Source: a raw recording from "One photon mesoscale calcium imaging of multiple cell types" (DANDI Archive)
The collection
One-photon widefield imaging of the dorsal cortex of mice with GCaMP6 in excitatory neurons (imaged awake and anaesthetized) or in PV, SOM or VIP inhibitory interneurons (imaged awake), so that cortex-wide activity can be compared across brain states and cell types.

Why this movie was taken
It is one of the anaesthetized, excitatory-neuron recordings; the same mouse was also filmed awake. It was not chosen for what it shows. No stimulus or behaviour is recorded; the anaesthetic is not named. Both hemispheres are seen from above, nose up, possibly mirrored. Left: raw 470 nm fluorescence, vessels dark. Right: 470 nm dF/F minus 395 nm (largely calcium-insensitive) dF/F, each against the pixel's median in this clip, from -3.7% (black) to +4.2% (white); brighter means more calcium. Grey levels are therefore relative to this clip. The signal is pooled, without single cells. Vessel-shaped changes and flicker outside the brain are residual blood or movement signals. Each wavelength was taken at 10 Hz; 3 raw frames are averaged per movie frame (0.3 s), 200 frames, 0 to 59.7 s. Smoothed 1.5 px; no motion or bleaching correction. Spatial scale not reliably recorded.

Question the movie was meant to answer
How, if at all, does pooled excitatory-neuron calcium vary over time and across the two hemispheres under anaesthesia?

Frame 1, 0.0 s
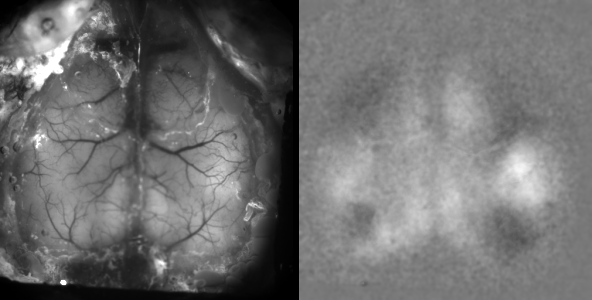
The dorsal cortex of an anaesthetized mouse is captured with its two hemispheres unequally active, most strongly in one lateral parietal area. The tissue is a sheet of excitatory neurons expressing GCaMP6. When they spike, calcium enters through voltage-gated channels and the indicator brightens, so each point pools many cell bodies, dendrites and axons, weighted toward the upper layers. Local recurrent connections and thalamic input normally recruit neighbouring neurons together, and callosal axons link matching areas across the midline. Under many anaesthetics, other work shows populations alternating between depolarized, firing Up states and silent Down states, often as travelling waves. With no stimulus recorded, the movie probes this spontaneous activity.

Calcium is now highest in that lateral area, probably somatosensory cortex, at about 3% above its median, while its counterpart across the midline is raised about half as much. The same hemisphere has a weaker frontal focus, perhaps motor cortex, which somatosensory cortex excites directly. Cortex beside the posterior midline, probably retrosplenial, is raised about 2% on both sides almost equally, whereas a posterolateral zone in each hemisphere is much lower, near or below its own median. The pattern is therefore regional and only partly mirrored, not a uniform cortical Up state. One frame cannot show whether it is rising, fading or travelling, and faint vessel-shaped lines mark residual blood signal.

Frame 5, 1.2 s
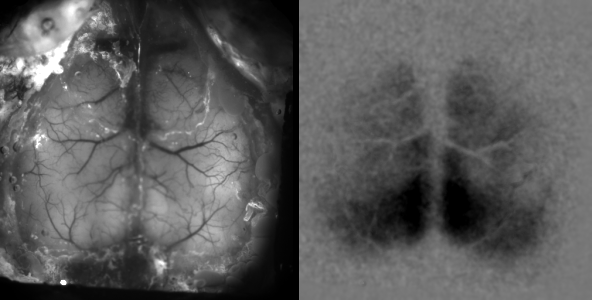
Excitatory neurons across both hemispheres have gone from a broad active episode to a shared quiet phase, as expected if an Up state ends in a Down state. Frontal and lateral parietal calcium became more bilateral by 0.3 s. By 0.6 s activity had recruited more medial parietal and posterior cortex, so the opening asymmetry preceded a nearly cortex-wide event. Calcium then ebbed, with a paired dip beside the midline at 0.9 s, probably retrosplenial cortex, before most of the dorsal cortex fell below its median by 1.2 s, deepest posteromedially.

Once firing stops, calcium is cleared and GCaMP6 dims, so spiking probably fell slightly earlier. Potassium currents, synaptic fatigue and inhibition could end the recurrent firing, while callosal and thalamic pathways could align the hemispheres; none is measured here. Unchanged signal outside the brain argues against lamp flicker. Vessels stand out largely because they dim less than neural tissue, though residual blood signal may contribute.

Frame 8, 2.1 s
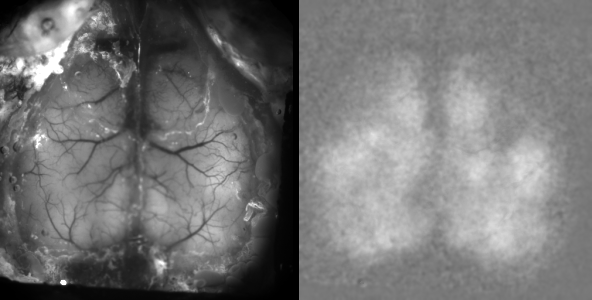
Excitatory neurons have left the quiet phase and entered a new nearly cortex-wide active episode, consistent with a Down-to-Up transition. The quiet phase first deepened and spread until 1.5 s. At 1.8 s calcium was recovering unevenly: lateral and posterior cortex rose first, further along in one hemisphere, while paired posterior strips beside the midline, probably retrosplenial cortex, were still the lowest tissue. By 2.1 s nearly all areas in both hemispheres exceeded their medians. The strips had by then made the largest jump, 3 to 4% in 0.3 s, so they started from a deeper low but did not stay behind.

This swing, mostly within 0.3 s, suggests regenerative recruitment: a few firing neurons excite their neighbours through recurrent synapses, perhaps helped by thalamic input, and callosal axons could help align the sides. Three-tenths-of-a-second sampling cannot locate the origin; in rats under isoflurane, such recruitment typically crosses the cortex within 0.1 s (PMC7835516). Activity remains regional, with matched medial frontal foci but a compact lateral parietal focus in the later-recovering hemisphere. Blood flow usually changes more slowly, and the vessels' loss of relative brightness supports the earlier view that tissue dimming exposed them.

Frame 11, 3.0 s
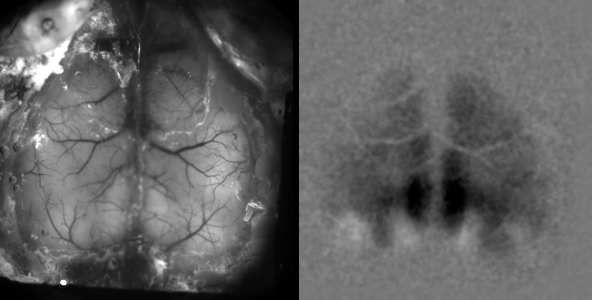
Excitatory neurons have ended the second active episode area by area, with posterior cortex falling silent before frontal cortex. By 2.4 s calcium was already below median in the paired strips beside the midline, probably retrosplenial cortex, and along the posterior edge, while frontal and lateral parietal areas stayed high. Activity persisted mainly in frontolateral cortex at 2.7 s, then that too fell below median by 3.0 s, with the strips now lowest. This order fits a Down state spreading forward, but areas stopping independently would look similar at this sampling.

Posterior cortex did not simply stay silent: small patches in both hemispheres, probably visual areas, rose by 2.7 s and some remain raised as most other areas dim. They probably mark a local Up state, sustained by recurrent or thalamic drive, that did not recruit the whole cortex. Retrosplenial neurons also recovered partly at 2.7 s before their deepest fall, so their activity cycles faster than the frontal episode. Matched timing across the midline again suggests callosal or shared thalamic coordination.

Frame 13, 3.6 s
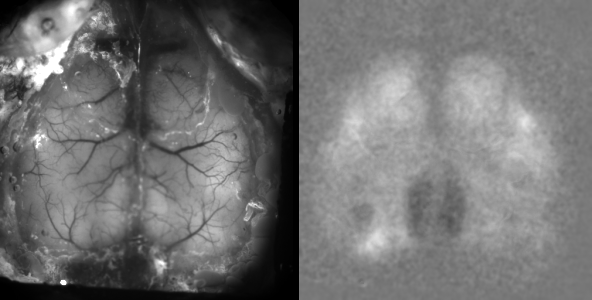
Excitatory neurons have entered a third widespread active episode, but visual-like posterior cortex led it. By 3.3 s its paired lateral patches had brightened, more extensively in one hemisphere, while most cortex stayed below median. By 3.6 s frontal and lateral cortex had risen on both sides, while retrosplenial-like cortex had only partly recovered and remained below median.

The earlier local Up state therefore preceded broader recruitment, qualifying my view that it stayed local. It may have seeded the episode through cortical or thalamic connections, but the near-simultaneous frontal rise, far from the patches, also allows multiple starting sites or a common thalamic drive. A bright spot in the other hemisphere's lateral parietal cortex at 3.3 s lay along a vessel, so it may be residual blood signal and not a separate start.

In the more active posterior patch, the early peak has fallen from about 3% to 1% above median and the tissue at its front edge is near median, while neighbouring tissue toward the midline is now brightest at about 3%. This fits activity spreading into recovered neurons as the early site becomes temporarily unresponsive, probably through potassium currents or synaptic fatigue.

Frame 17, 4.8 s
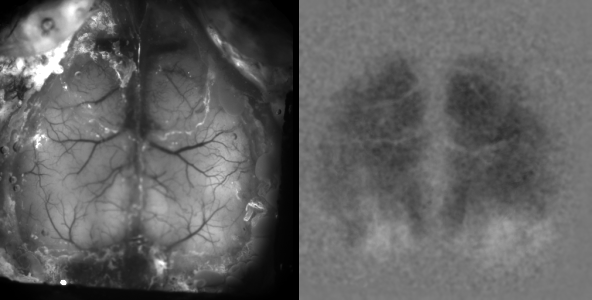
Excitatory neurons have ended the third episode in the same order as the second: posterior cortex fell silent first, then frontal and parietal cortex. Activity narrowed to matched frontolateral bands by 3.9 s, then faded there as parietal and posterior foci strengthened in one hemisphere at 4.2 s. By 4.5 s both posterior cortices were far below median, deepest in the retrosplenial-like strips, which had recovered by 4.2 s, while a parietal band stayed mildly raised. By 4.8 s that band and frontal cortex had dimmed too.

Visual-like cortex has meanwhile risen above median on both sides, swinging from its trough within 0.3 s. Posterior networks therefore seem to run through Up and Down states out of step with frontal ones, perhaps because local potassium currents and synapses recover at different rates or thalamic drive differs. The repeat supports posterior-to-frontal Down-state propagation without proving it. The matched rebound again suggests coordination across the midline, and may precede another broad episode.

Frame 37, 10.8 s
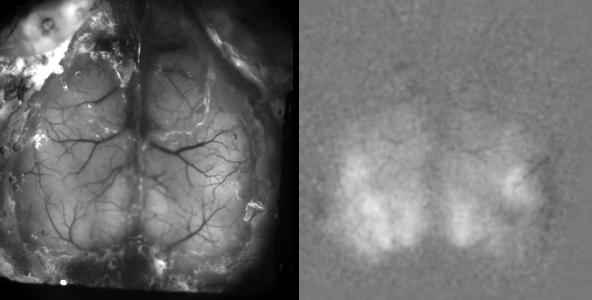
Excitatory neurons have shifted from nearly cortex-wide episodes to more regional ones, ending in a strong, bilateral parietal and posterior active state that leaves the frontal pole near its median. The visual-like rebound did not ignite a broad episode: retrosplenial-like cortex fell deeply low by 5.1 s, frontal cortex was active without posterior cortex at 5.4 s, and nearly all cortex was quiet at 6.0 to 6.3 s. At 6.9 s posteromedial cortex was active while frontolateral and posterolateral areas were low. By 8.7 s this had reversed: lateral parietal and visual-like cortex were high around a sharply bounded, low retrosplenial-like pair. That pair joined the active areas by 9.3 s, then dropped with the rest of posterior cortex to a deep low at 10.2 s, when activity survived mainly in one lateral parietal area. By 10.5 s the pair had swung back by more than 4% within 0.3 s, and very active cortex now lies beside it.

Retrosplenial-like cortex thus seems to be a partly separate network, perhaps driven by different thalamic inputs. Its return from the deepest low was as fast as its neighbours', so any potassium current or synaptic fatigue that held it silent was short-lived or overridden. Its matched boundaries suggest callosal or shared thalamic coordination. My earlier posterior-to-frontal shutdown order is not fixed: at 9.0 s frontal cortex was already low while visual-like cortex stayed near or above median.

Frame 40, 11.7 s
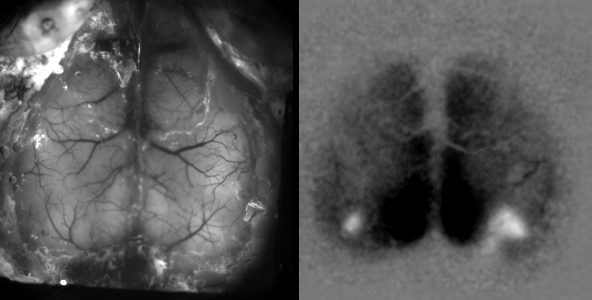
Excitatory neurons have carried the parietal-posterior episode forward, then dropped into a nearly cortex-wide quiet phase, consistent with a Down state, while paired visual-like patches stay active. At 11.1 s matched lateral parietal foci extended toward sensorimotor cortex as posterior activity persisted. By 11.4 s the medial strips had fallen below median along almost their whole length, while lateral parietal cortex remained high, especially in one hemisphere. By 11.7 s those areas had dimmed too, and posteromedial cortex, including the retrosplenial-like strips, was at the display floor. This shutdown therefore ran mainly medial to lateral, further weakening a fixed posterior-to-frontal order.

The larger surviving patch lies where posterolateral cortex had been near its median at 10.8 s and brightened only by 11.4 s. Its neurons were probably less fatigued and could sustain a local Up state. The smaller counterpart lies in the hemisphere whose posterior cortex had already been strongly active. Callosal or shared thalamic input could link the pair.

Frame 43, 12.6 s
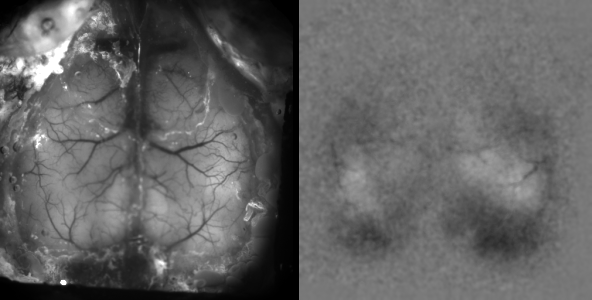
Excitatory neurons have come out of the near-global quiet phase into only a weak, regional active state, centred on parietal cortex. Posteromedial cortex rose from its floor by 12.0 s, too fast for a blood-flow change and consistent with renewed firing, but unevenly: cortex flanking the retrosplenial-like strips was about 1% below median while the strips were still about 2.5% below. The visual-like patches were fading. By 12.3 s calcium was mildly raised in lateral parietal cortex on both sides, with the strips again last to recover. By 12.6 s the strips are within 1% of median, and one hemisphere's parietal activity has extended toward the midline.

The former visual-like patches have meanwhile reversed: their territories are now lowest, most deeply and broadly where the larger patch had been. This strengthens the idea that a local Up state leaves its neurons temporarily unresponsive, probably through potassium currents or synaptic depression. The patches may have recruited adjacent parietal cortex as they ended, but independent thalamic or local starts remain possible. Frontal cortex has only returned near median, and its lateral parts remain slightly low, so recovery from a Down state need not ignite a cortex-wide episode.

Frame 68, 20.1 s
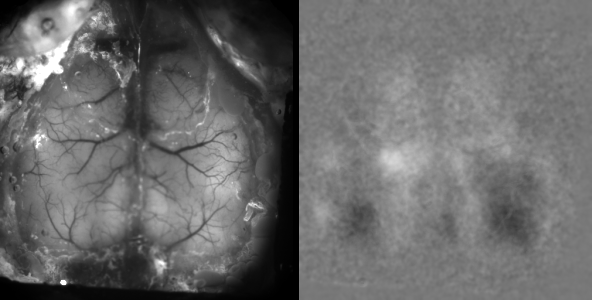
Excitatory neurons keep alternating between widespread and local states, and now show weak, mainly frontal and medial activity with one parietal focus. Nearly all cortex was deeply quiet at 13.2 to 13.5 s, with the retrosplenial-like strips at or near the display floor, while visual-like patches fired, on both sides by 13.5 s, and outlasted it to 13.8 s. Mild widespread activity at 15.0 s gave way to another deep quiet phase at 15.6 s. Visual-like foci then rose on both sides at 16.5 s and peaked together at 16.8 s, but only one lasted: the hemisphere with the larger patch at 11.7 s held about 4% to 17.7 s, while its counterpart faded from 17.1 s. The current parietal focus is in the other hemisphere. Callosal or shared thalamic input could therefore start matched local Up states together without making both persist.

After a nearly cortex-wide quiet phase at 18.0 s, frontal and parietal cortex recovered by 18.6 s with the retrosplenial-like strips still low. By 18.9 s a broad episode strongly included the strips, so their separation is conditional. Visual-like cortex was low in both hemispheres by 18.3 s and is low again now. Local fatigue could contribute on both sides, but the low was nearly as deep where the focus had been brief as where it had lasted, so withdrawn thalamic drive is also possible.

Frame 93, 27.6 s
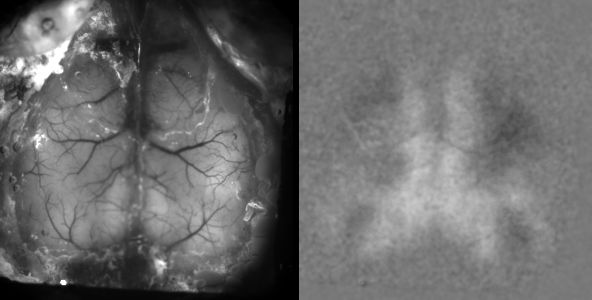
Excitatory neurons are cycling between broad episodes and states in which medial and lateral cortex oppose each other, and the midline is now active. Broad episodes came at 20.4, 21.9, 23.7 and 25.5 s. Between them retrosplenial-like calcium was raised while frontolateral cortex was low at 21.3, 22.5 and 24.3 to 24.6 s. The reverse came at 24.0 s, and the strips opposed medial parietal cortex most sharply at 26.7 s, when they lay 2 to 3% below median as it rose by about as much. Medial and lateral networks are therefore separable, but they often join.

A visual-like focus at 20.7 to 21.0 s was again far stronger in the hemisphere that held one at 17.7 s. Paired foci at 25.2 s were low by 25.5 s, as frontal and parietal cortex became active, fitting local fatigue or spread; the low was about equal on the two sides although the foci were not, so fatigue alone may not set its depth.

Bilateral retrosplenial-like firing at 27.3 s preceded the present state, in which calcium runs along both medial strips from posterior into medial frontal cortex while frontolateral areas are low. Retrosplenial-like cortex can therefore lead, correcting my impression that it is usually last to recover. Retrosplenial neurons project to secondary motor cortex (PMC12014379), which could carry this recruitment, though staggered thalamic drive could mimic it.

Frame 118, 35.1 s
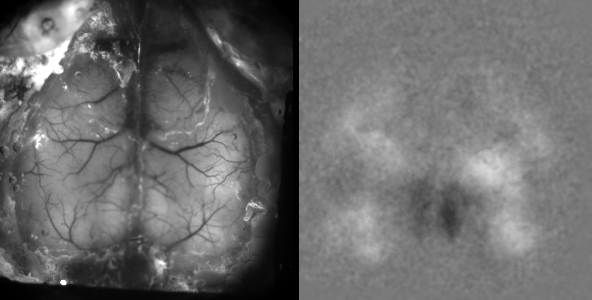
Excitatory neurons in retrosplenial-like cortex have just ended a sustained Up state, dropping from about 3% above median to 1% below within 0.3 s while parietal and visual-like cortex stays active, more strongly in one hemisphere. The strips were strongly raised from 33.9 s and peaked near 4% at 34.2 s, with parietal and visual-like territories low on both sides at first. Visual-like cortex joined by 34.5 s and a parietal focus by 34.8 s, before the strips fell, so the exchange was staggered. Neurons recovering from a Down state probably become excitable as their active neighbours fatigue, although alternating thalamic drive could do the same.

Partnerships among areas are temporary. At 33.9 s frontolateral cortex was mildly active alongside retrosplenial-like cortex, with quiet parietal cortex between them. At 28.8 s frontolateral cortex was raised while posteromedial cortex was low, and 0.3 s later activity was widespread.

Paired visual-like foci at 30.6 to 31.2 s began equal, then became twice as strong in the hemisphere now more active, amid widespread mild activity. A dip at 31.8 s ended that episode. The next broad rise followed a bilateral retrosplenial-like and medial parietal burst at 32.4 s, so the visual-like foci probably did not start it directly. Bilateral timing is again better matched than strength, so callosal or shared thalamic links probably align the hemispheres without equalizing local recruitment.

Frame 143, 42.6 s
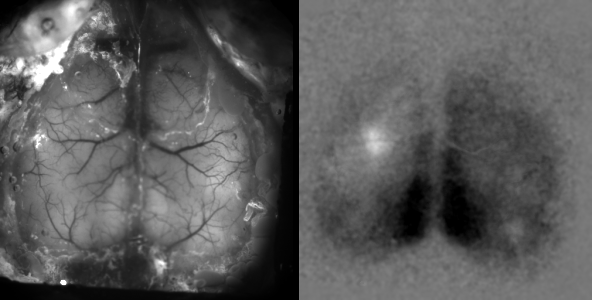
Excitatory neurons have passed through three broad episodes and a long posterior Up state into a deep, nearly cortex-wide quiet phase, yet one hemisphere keeps a compact active focus, probably in sensorimotor cortex. A retrosplenial-like burst of about 4% at 36.0 s and matched parietal activity at 36.3 s gave way to posterior silence at 36.6 s. Frontolateral cortex rose as posterior cortex fell, retrosplenial-like cortex returned by 36.9 s, and a bilateral episode with paired sensorimotor and visual-like foci filled the cortex at 37.2 to 37.5 s. Visual-like cortex was low while frontolateral cortex stayed raised at 38.4 to 39.0 s, before activity spread again at 39.3 s. After a broad quiet phase at 39.9 s, visual-like cortex stayed active on both sides from 40.8 to 42.3 s, mostly with frontolateral cortex low.

The retrosplenial-like strips were strongly active at 41.4 s and had faded almost to median by 42.3 s; both are now at the display floor. The visual-like patch brightest at 42.3 s is less deeply low than those strips, so preceding firing alone does not set the depth.

The focus rose at 42.0 to 42.3 s, during the posterior Up state, and has outlasted it at undiminished strength. Its weaker counterpart has fallen below median, extending local independence from visual-like to sensorimotor cortex, even as the posteromedial shutdown remains bilateral.

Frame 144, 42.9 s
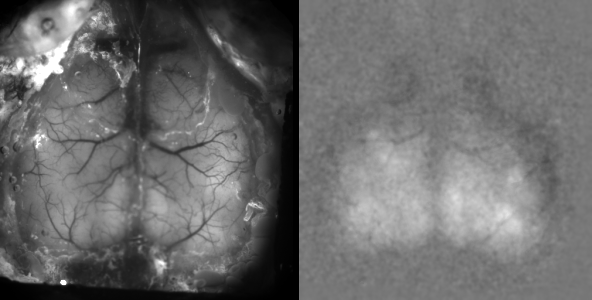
Excitatory neurons have jumped from the deep quiet phase into a bilateral parietal-posterior active state within 0.3 s, consistent with a Down-to-Up transition. The retrosplenial-like strips went from the display floor to above median together with their neighbours, so deep silence did not delay their recovery. That weakens my use of depth as a sign of lasting fatigue; strong synchronous input, perhaps thalamic, may have overridden any remaining potassium current or synaptic depression, or these may already have eased.

The sensorimotor focus has meanwhile faded to mild activity, with raised calcium now extending behind it and toward the midline. It may have helped recruit parietal cortex. However, the strongest activity is visual-like cortex in the opposite hemisphere, where a patch was already less depressed at 42.6 s, so several starting sites or common drive are equally plausible. Frontal cortex remains slightly below median on both sides, so this rapid recruitment is again regional.

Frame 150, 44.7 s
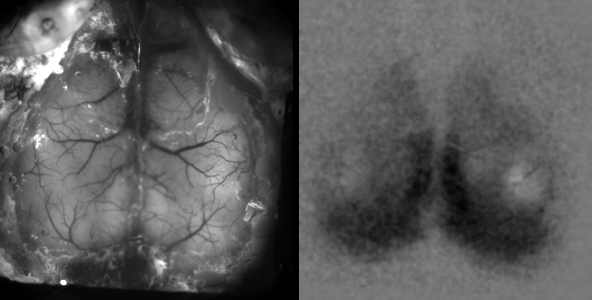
Excitatory neurons have broken the parietal-posterior episode into brief local active states, then entered a deep posterior and medial quiet phase. The episode peaked at 43.2 s and collapsed within 0.3 s, leaving matched parietal foci. A visual-like patch followed at 43.8 s in the hemisphere with the stronger visual activity.

By 44.1 s a compact posteromedial focus, probably posterior retrosplenial cortex, flared in the other hemisphere; by 44.4 s its counterpart had joined as visual-like cortex became deeply low on both sides. This lag fits callosal recruitment across the midline, although shared thalamic drive reaching unequally excitable neurons could produce it too. The front part of the retrosplenial-like strips stayed low, so my treatment of each strip as one unit was too simple.

Both posteromedial foci have now swung far below median, consistent with potassium currents or synaptic depression after intense firing. A lateral parietal focus persists in one hemisphere, another local Up state within a bilateral shutdown.

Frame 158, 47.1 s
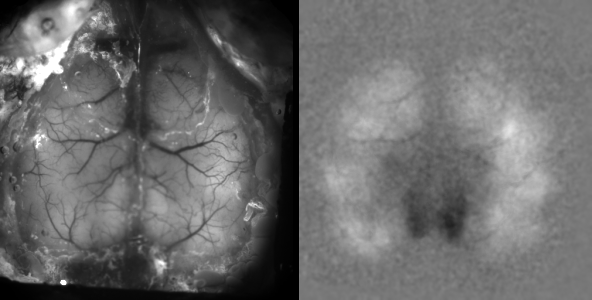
Excitatory neurons have cycled from near-global silence through two more brief posteromedial Up states into a lateral active ring around quiet midline cortex. The surviving parietal focus was engulfed by 45.0 s, so its neurons only delayed joining the Down state. Matched parietal bands were active again by 45.6 s.

Posterior retrosplenial-like cortex flared at 45.9 s, unequally across the midline, while visual-like cortex was low, repeating the 44.4 s pairing. By 46.2 s it had collapsed, most deeply in the hemisphere with the weaker flare. Local fatigue from firing alone therefore does not explain that depth; callosal recruitment of inhibition or lost thalamic drive could contribute. At 46.5 s a weaker paired flare returned at the posterior end of both strips, while their front parts and nearly all other cortex were low, so posterior retrosplenial neurons again fired within a broad Down state, and only 0.3 s after a collapse.

Activity was mild and widespread at 46.8 s, with visual-like areas still low. Those areas are now active with lateral parietal and frontal cortex, as retrosplenial-like and medial parietal cortex dims. This 0.3 s exchange again suggests posterior networks alternating, through unequal recovery or shifting thalamic input.

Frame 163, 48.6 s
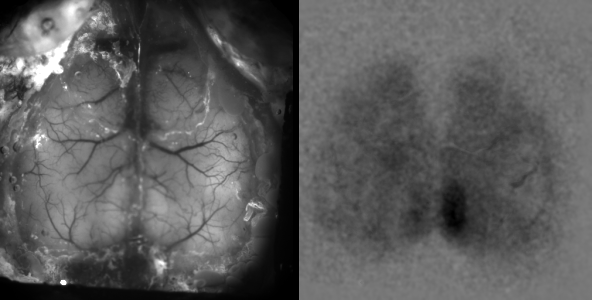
Excitatory neurons have carried the lateral active state into a frontal-parietal episode, restarted part of it, then fallen into a nearly cortex-wide quiet phase. By 47.4 s the retrosplenial-like strips had recovered to about median and activity filled bilateral frontal and parietal cortex, as one visual-like area dimmed before its counterpart. Activity had narrowed mainly to lateral parietal cortex by 48.0 s, with frontolateral areas low.

At 48.3 s matched lateral parietal and medial frontal foci brightened again while posterior cortex sank further. Surviving parietal firing may have re-excited frontal neurons, though shared thalamic drive could restart both; posterior neurons were probably refractory or lacked that input.

By 48.6 s both hemispheres had shut down within 0.3 s, consistent with a Down state. The deepest lows shifted from posterior cortex toward the midline, reaching the display floor in only one retrosplenial-like strip. That strip had not fired strongly in this interval, so lost excitation or recruited inhibition fits better than local fatigue alone.

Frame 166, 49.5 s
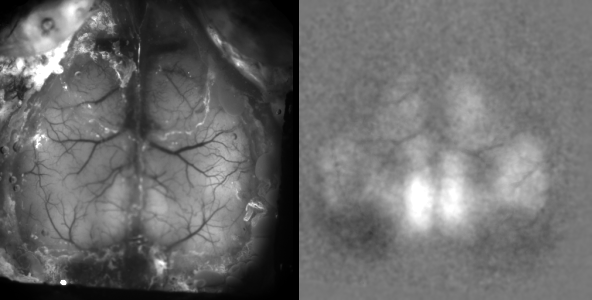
Excitatory neurons have left the quiet phase through the midline: retrosplenial-like cortex entered a strong, sustained Up state first, and medial frontal cortex joined later. By 48.9 s both strips were bright, with lateral parietal cortex rising more in one hemisphere, while frontal cortex stayed below median. Medial parietal areas joined by 49.2 s, and by 49.5 s paired medial frontal foci had appeared. Known retrosplenial-to-medial-frontal connections (PMC12014379) could carry this recruitment, though staggered thalamic drive could mimic it.

The strip that had been at the display floor rebounded within 0.3 s, almost matching its counterpart, again showing that deep silence need not mean refractoriness. Both strips have stayed high through 49.5 s, at 2 to 4% above median, unlike the brief flares at 44.4 to 46.5 s but like the run at 33.9 to 34.8 s, so recurrent or thalamic input is probably maintaining firing.

Visual-like cortex stayed low on both sides, deepest around 48.9 to 49.2 s without a visible preceding burst, so withdrawn drive or recruited inhibition fits better than fatigue. It is now recovering, further along in the hemisphere with stronger parietal activity.

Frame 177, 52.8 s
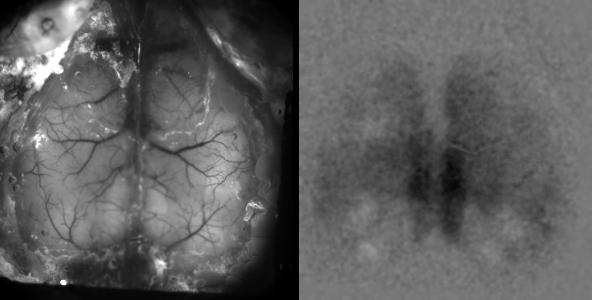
Excitatory neurons in retrosplenial-like cortex have turned the sustained Up state into repeated bilateral bursts, ending in a broad quiet phase. After fading from 50.1 s and dipping below median at 50.4 s, both strips were bright again at 50.7 and 51.6 s, with only partial dimming at 51.0 s. Medial frontal cortex did not join these later bursts, and frontolateral cortex was deeply low at 50.7 to 51.0 s, so the recruitment I suggested is conditional. Frontal neurons may have been refractory or lacked thalamic drive.

Visual-like cortex kept its own timing. A focus at 50.1 s was much stronger in the hemisphere that was recovering ahead. After paired lows at 50.7 s the same hemisphere led again at 51.3 to 51.6 s, with a weaker patch opposite. By 52.2 s both areas were low while matched sensorimotor foci rose, and at 52.5 s visual-like foci joined them, now equal on the two sides. Unequal local excitability could explain the repeated bias, although unequal expression or optical access could also contribute.

Now the strips are deeply low, more so in the hemisphere slightly brighter at 51.6 s. This fits potassium currents or synaptic depression accumulating over several bursts, although earlier mismatches show fatigue is not the only cause. Visual-like cortex has meanwhile faded only to near median, without a matching plunge.

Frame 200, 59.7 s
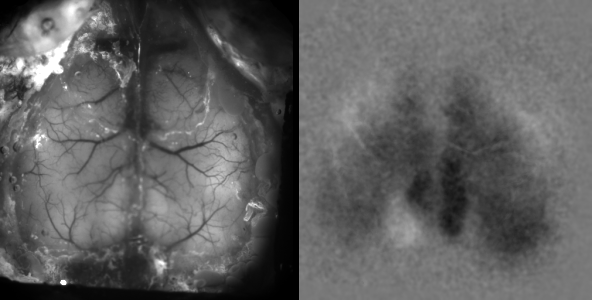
Excitatory neurons have continued in regional Up and Down states, paced by fast retrosplenial-like bursts, and the clip ends in a broad quiet phase with one posterior Up state beside the midline. Paired posterior retrosplenial-like foci fired at 53.1 s and again at 54.0 s, while the front of both strips and most other cortex were deeply low. By 54.3 s activity filled more of each strip, which fits forward recruitment. It broke off at 54.6 s as parietal cortex rose, so the frontal and matched sensorimotor activity of 54.9 to 55.2 s belonged to the next burst.

A bilateral posterior band was active while frontal and parietal cortex was low at 56.4 to 56.7 s. The strips were deeply low at 57.0 to 57.3 s, active at 57.6 to 57.9 s, low at 58.5 s and strongly active with paired visual-like cortex at 59.1 s. Potassium currents or synaptic depression may end each burst, but recovery can take less than a second.

At 59.4 s posteromedial cortex was still active on both sides. The present focus is what remains in one hemisphere, its counterpart having dropped from about 1% above median to 1% below. Over the minute, matched areas rose and fell together with no lag resolved at this sampling, least tightly in visual-like cortex. Callosal or shared thalamic drive probably aligns the hemispheres, while local excitability decides which areas join and for how long.

